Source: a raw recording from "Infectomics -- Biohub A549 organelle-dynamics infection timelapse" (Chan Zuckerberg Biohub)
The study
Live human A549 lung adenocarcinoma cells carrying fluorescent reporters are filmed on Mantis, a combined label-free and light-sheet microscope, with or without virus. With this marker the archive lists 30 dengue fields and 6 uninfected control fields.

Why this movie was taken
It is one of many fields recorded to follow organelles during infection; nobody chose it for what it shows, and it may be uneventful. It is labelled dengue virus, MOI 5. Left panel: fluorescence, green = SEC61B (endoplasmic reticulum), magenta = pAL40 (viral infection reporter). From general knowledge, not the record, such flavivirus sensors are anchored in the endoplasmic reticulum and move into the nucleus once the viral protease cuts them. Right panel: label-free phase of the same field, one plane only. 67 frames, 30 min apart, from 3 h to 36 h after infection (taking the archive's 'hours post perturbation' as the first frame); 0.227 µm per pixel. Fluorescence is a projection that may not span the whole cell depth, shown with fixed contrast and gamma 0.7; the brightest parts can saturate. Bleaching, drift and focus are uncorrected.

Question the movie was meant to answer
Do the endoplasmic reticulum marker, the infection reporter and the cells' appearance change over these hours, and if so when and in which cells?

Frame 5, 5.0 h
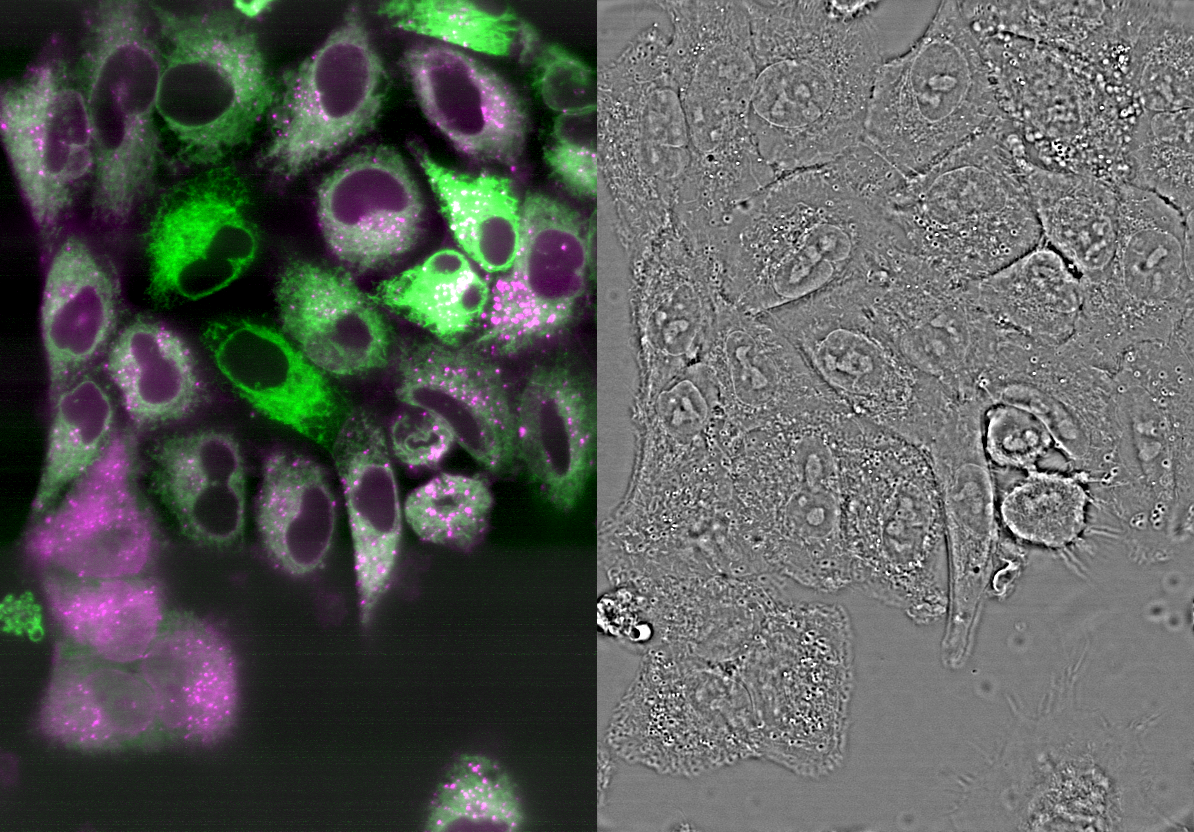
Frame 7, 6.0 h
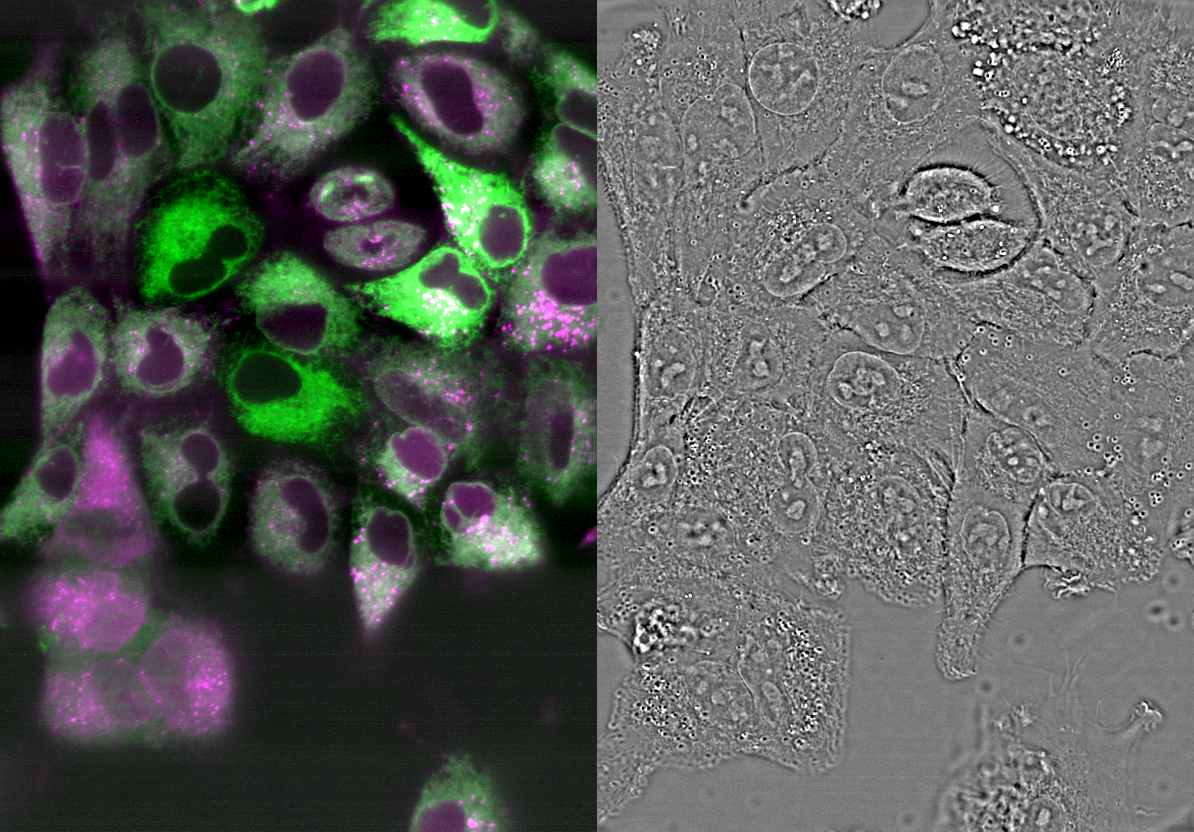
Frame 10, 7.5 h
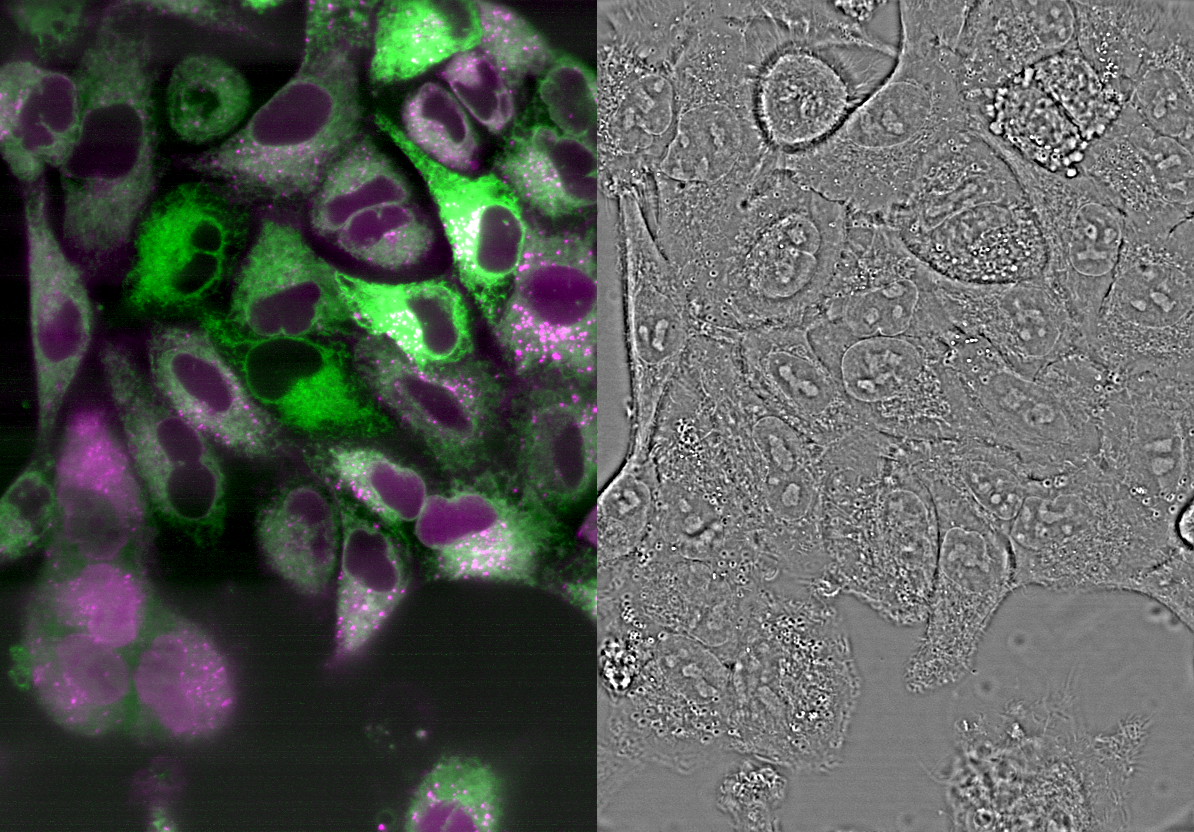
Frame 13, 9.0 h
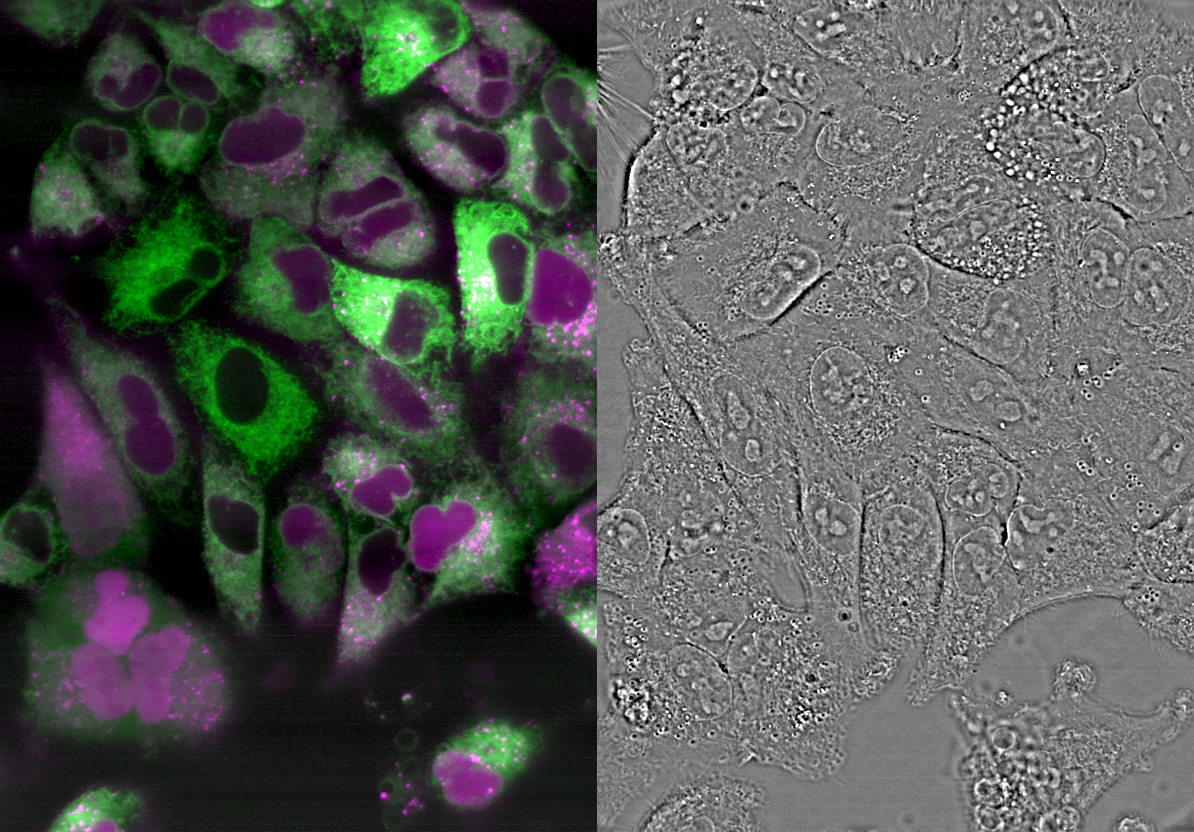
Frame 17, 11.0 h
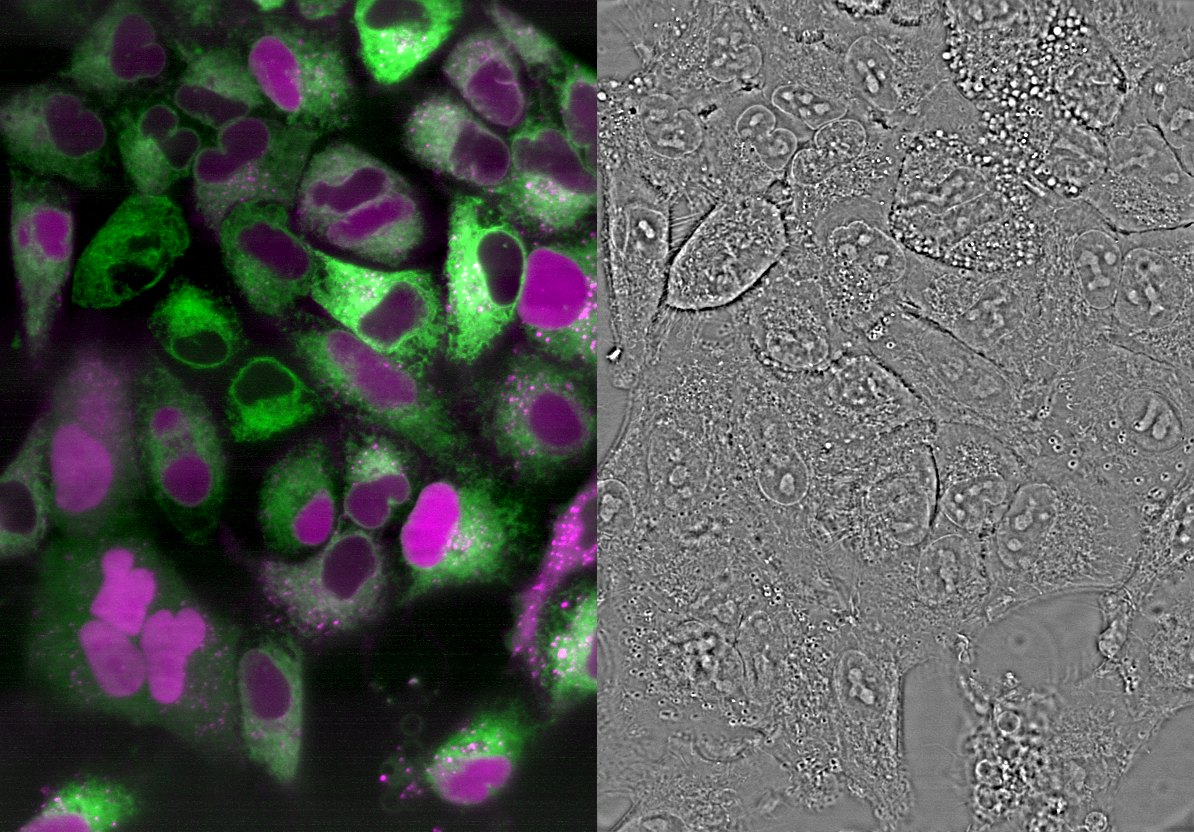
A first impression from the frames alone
One sister had an abnormal nucleus at birth, then released sensor, then had a very slow mitosis; the other did none of these. Frames: at 5.0 h one daughter shows two SEC61B-free compartments that soon look like one lobed nucleus, while its sister's nucleus is smooth. The lobed daughter fills its nucleus with pAL40 from about 13 h, contracts at 24.5 h and gives two cells only at 30.0-31.0 h. The smooth daughter keeps a dark nucleus, enters mitosis about 3 h later (27.5 h) and finishes about 2 h earlier (cleaving at 28.0 h). Established: chromosome errors and failed spindle attachment can each delay mitosis. Inference: the slow mitosis may be inherited from a faulty first division rather than caused by virus, or infection may add to it. The notes treat these events separately; joined, they give a matched pair with two competing causes. It is one pair only.

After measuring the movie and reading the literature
One sister cell divided slowly, cause unknown
Of two sister cells, the one born with a pinched nucleus later released the infection sensor and took about six hours to divide while its sister took about one, but this was the only slow division among twelve sensor-positive ones, so the single pair does not show why.

The test that would decide the cause could not be run: only one cell that I tracked was pinched at birth and then filmed through its next mitosis, and there is no DNA label. What follows is one pair of sisters.

The first reader tracked them correctly. The lower daughter appeared with two SEC61B-free compartments at 5.0-5.5 h that became one constricted nucleus by 6 h. Its nuclear pAL40 rose from 0.16 at 11 h to 0.53 at 17 h. It rounded at 24.5 h, showed no rimmed nucleus until cleavage at 30 h, and gave two rimmed, sensor-positive daughters by 31 h: about 6 h. The upper daughter, smooth at birth and notched later, kept uncut reporter in its ER and a dark nucleus, lost its envelope at 27.5 h and had two rimmed nuclei at 28.5 h: about 1 h. Its daughters stayed dark to 36 h. These events are seen.

The cause is not. Sensor release is not sufficient: 11 of 12 converted mitoses, in wells D3 and D4, lacked a rimmed nucleus for only one or two frames. A lobed nucleus before mitosis is not sufficient: 7 of 7 other lobed cells were quick. A pinched nucleus just after division was seen in six other divisions, three of them in the uninfected-like D2 field, and sometimes smoothed within hours. It looks like ordinary nuclear rebuilding in this line (inference), so 'abnormal' overstates it.

Against my reading: the only long mitosis was a converted one, with 0 of 7 closely viewed unconverted mitoses long. One of 12 against 0 of 7 cannot separate a rare viral effect from chance. Solidity of the two nuclei overlaps, and lobing before mitosis tests inheritance from birth only indirectly.

Could the imaging have made it? The two newborn compartments may be one lobed nucleus cut by the slab. The rounded cell also leaves the slab, so the missing rim late in mitosis is uncertain. The long rounding is real, because the phase image shows it independently in frames 44-54.

The archive has no paper. Nearest in print is live imaging of abnormal mitoses in Zika-infected progenitors (PMC5180086); dengue also disturbs centrioles and spindles in HeLa (PMC5303270). A micronucleus study found near-normal mitotic timing despite misaligned inherited chromatids (PMC6051344). Strong light prolongs mitosis (PMC10620154). What is left as new is one anecdotal pair. A sporadic delay of unknown trigger is most likely (about 65%).

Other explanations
(a) Delay inherited from a faulty first division: about 12%. For: order of events; a lobed granddaughter nucleus. Against: no lagging chromosome or lasting separate micronucleus seen; pinching in 6 other divisions; 7 of 7 lobed cells on time; in RPE-1, micronucleus-derived misaligned chromatids left mitotic timing near normal (PMC6051344). Direct test not possible here (n = 1).
(b) Dengue slowed this mitosis: about 15%. For: it was the converted sister; 1 of 12 converted against 0 of 7 unconverted; dengue can disturb centrioles and spindles (PMC5303270). Against: 11 of 12 converted mitoses short, including brighter nuclei (main A, G).
(c) Light damage can prolong mitosis (PMC10620154). Neighbours under the same illumination were normal. Counted inside the 65% as one possible sporadic trigger; untested.
(d) Contact with a dying neighbour lying against the cell in frames 42-55: about 5%, untested.
(e) A rounded dying cell, not a mitosis: about 3%. Against: prophase-like invaginations, a dark central zone in frames 44-46, then two rimmed pAL40-positive daughters to frame 67.
(f) Swapped tracks: excluded.
(g) Made by projection, sampling or excerpting. The two compartments at birth: quite possibly one lobed nucleus cut by the slab. The missing nuclear rim in frames 47-54: could be partly loss of the cell from the slab, so early nuclear re-formation there cannot be ruled out. The long rounding: no, because the separate phase image shows a round cell in all frames 44-54.

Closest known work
Nearest: PMC5180086 (opened, passages read): live imaging of Zika-infected neural progenitors shows more abnormal mitoses, laggards and micronuclei than mock. Same: abnormal mitosis in flavivirus-infected live cells. Differs: Zika, H2B label, population counts. Left as new: only that one converted dengue-exposed A549 cell had a 6 h mitosis while its unconverted sister took 1 h; a single anecdote.
PMC5303270 (opened, passages read): Zika and dengue-2 in HeLa give extra centriolar foci and spindle-positioning defects, by immunofluorescence. Differs: other cells, and no single-cell mitotic duration or sisters in the passages returned.
PMC6051344 (opened, passages read): micronucleus chromatids missegregate in the next division but mitotic timing is like controls; uninfected RPE-1; argues against inheritance of delay.
PMC6505630 (not opened, abstract only): micronuclear chromosomes missegregate at the next division in PtK1 cells.
PMC9640912 (opened, passages read): dual reporter of ER and dengue infection in U2OS; searching it for mitosis, division and daughter returned nothing about cell division.
PMC10620154 (opened, passages read): strong light prolongs mitosis in RPE-1.

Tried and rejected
Automatic nuclear segmentation leaked in several frames (main lower 34 and 36, upper 12-14, 20, 40-42), so solidity is approximate, and fixed-disk readings were used for pAL40; some of those disks also missed the nucleus (lower at 9 h, upper at 23 h, where green was high). Automatic mitotic-cell segmentation failed for interphase frames and for upper frames 47-49; only lower frames 44-55 are used from it. Dark compartments in a bright D2 cell (frames 29-45) looked like a fragmented nucleus; phase shows refractile vacuoles, so it was dropped. A C2 cell whose nucleus faded in frames 18-28 was checked as a possible control long mitosis; phase shows it spread until rounding in frames 29-30, though its nucleus is hard to see. Phase montages of D4, D2 and C3 could not be displayed (picture limit), so 'no other long mitosis' in the other movies rests on fluorescence montages and selected phase crops. Total daughters with pinched and smooth nuclei were not counted.

